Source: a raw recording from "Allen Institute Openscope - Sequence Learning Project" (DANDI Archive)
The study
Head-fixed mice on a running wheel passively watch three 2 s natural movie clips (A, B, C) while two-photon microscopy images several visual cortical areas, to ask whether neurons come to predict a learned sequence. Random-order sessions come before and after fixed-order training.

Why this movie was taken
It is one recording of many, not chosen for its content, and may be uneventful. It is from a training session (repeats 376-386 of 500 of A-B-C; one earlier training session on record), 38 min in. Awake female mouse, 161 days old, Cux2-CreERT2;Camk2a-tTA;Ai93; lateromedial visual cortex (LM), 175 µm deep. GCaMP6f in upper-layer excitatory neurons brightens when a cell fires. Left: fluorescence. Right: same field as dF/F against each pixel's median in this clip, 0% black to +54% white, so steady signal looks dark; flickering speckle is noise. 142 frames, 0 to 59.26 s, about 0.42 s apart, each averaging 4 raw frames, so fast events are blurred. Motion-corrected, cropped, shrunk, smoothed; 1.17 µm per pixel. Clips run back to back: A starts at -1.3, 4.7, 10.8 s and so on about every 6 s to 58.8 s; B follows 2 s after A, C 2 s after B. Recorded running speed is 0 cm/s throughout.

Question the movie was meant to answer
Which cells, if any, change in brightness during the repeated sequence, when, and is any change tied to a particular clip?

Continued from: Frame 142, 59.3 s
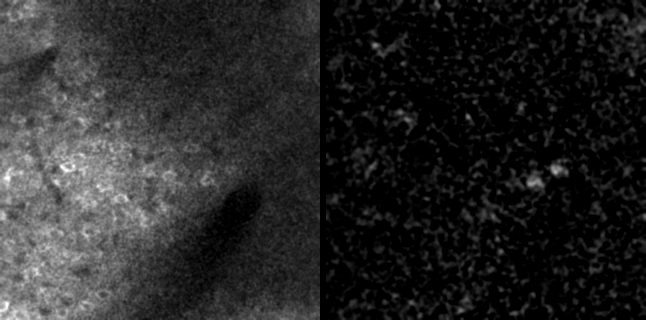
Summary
Layer 2/3 excitatory neurons of LM receive visual input, largely from primary visual cortex. When they spike, calcium enters and GCaMP6f brightens, then fades as calcium is cleared. Over this minute the stationary mouse's LM fired sparsely, passing activity among small, changing groups with silences between (for example 16.0 s, and only weak events at 46.2-48.8 s). Most flares were back at baseline within about a second. Silence does not mean no spikes: in GCaMP6 mice, fewer than 10% of isolated single spikes were detectable on average (PMC8060029).

Within this turnover some cells kept returning at one phase of clip C. The same two shaded-region neurons fired strongly just after C began at 2.9, 15.1, 27.3, 33.2 and 39.1 s, partly at 9.2 s and weakly at 57.2 s. The upper-border neuron followed about 1 s into C at 3.8, 27.7, 33.6, 39.9 and 45.8 s, and weakly at 57.6-58.0 s. Other cells were not clip-bound: the soma below the upper vessel fired in A (0.0, 29.8 s) and C (4.2, 22.3 s), and the edge neuron of 21.0 and 45.0 s also fired in A. The broadest co-activation, five separated somata, came at 29.8 s in A. Resting rings kept their places and contrast throughout, so the flares are not explained by depth shifts of several micrometres. A faint field-wide brightening that repeats with the clips, even in the vessel shadow, is probably mostly stray screen light.

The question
Yes, some cells are tied to a clip. The shaded pair rose within about 0.5 s of C on seven of ten passes, five of them strongly, and neither cell gave a comparable flare in A or B; the upper-border neuron fired in mid-C on six of ten and never clearly elsewhere. Both patterns are far beyond chance when the passes are shuffled in time. Of 114 active sites, 15 repeated at one sequence phase at a level that wrong repeat periods gave at none to two, so a minority of sites is sequence-locked. A cell near the vessel-shadow tip, lit 0.4-0.5 s into A at 23.1, 41.2 and 59.3 s, is a weaker candidate for A.

The pair follows C rather than predicting it: both cells were at baseline just before C and rose after it. Firing before C at 20.6 and 56.7 s was not a regular feature. This clip's fixed order cannot separate image tuning from sequence position. Another recording of this mouse three days later can: with clips and grey in random order, a pair with matching spacing and position relative to the vessels still responded to C after grey, A, B or C, the upper cell on ten of eleven passes and the lower on at least eight. C's opening imagery, not the learned order, therefore probably drives them; their identity across days rests on position.

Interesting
1. The two C responses vary independently: the pair missed 45.0 s while the upper-border cell fired at 45.8 s, and the pair fired at 15.1 s while the border cell stayed quiet. One shared arousal gate would not predict this; local adaptation, eye position or separate inputs could. Confidence is moderate; compare both with pupil size and gaze over all 500 repeats.

2. The matching pair responded to all ten C passes in a training session six days later, including the 45 s before the mouse's main running bout, against seven of ten here. Experience, brain state or a slightly different imaging depth could each raise reliability. Confidence is low from single minutes; whole sessions should be compared.

3. The bright-ring neuron near the thin vessel glows steadily at rest yet bursts only at 34.9 and 42.4 s, in different parts of A. High GCaMP6f expression probably explains the glow, but raised resting calcium is possible. Targeted electrical recording, or a calcium-insensitive reference label, would help.

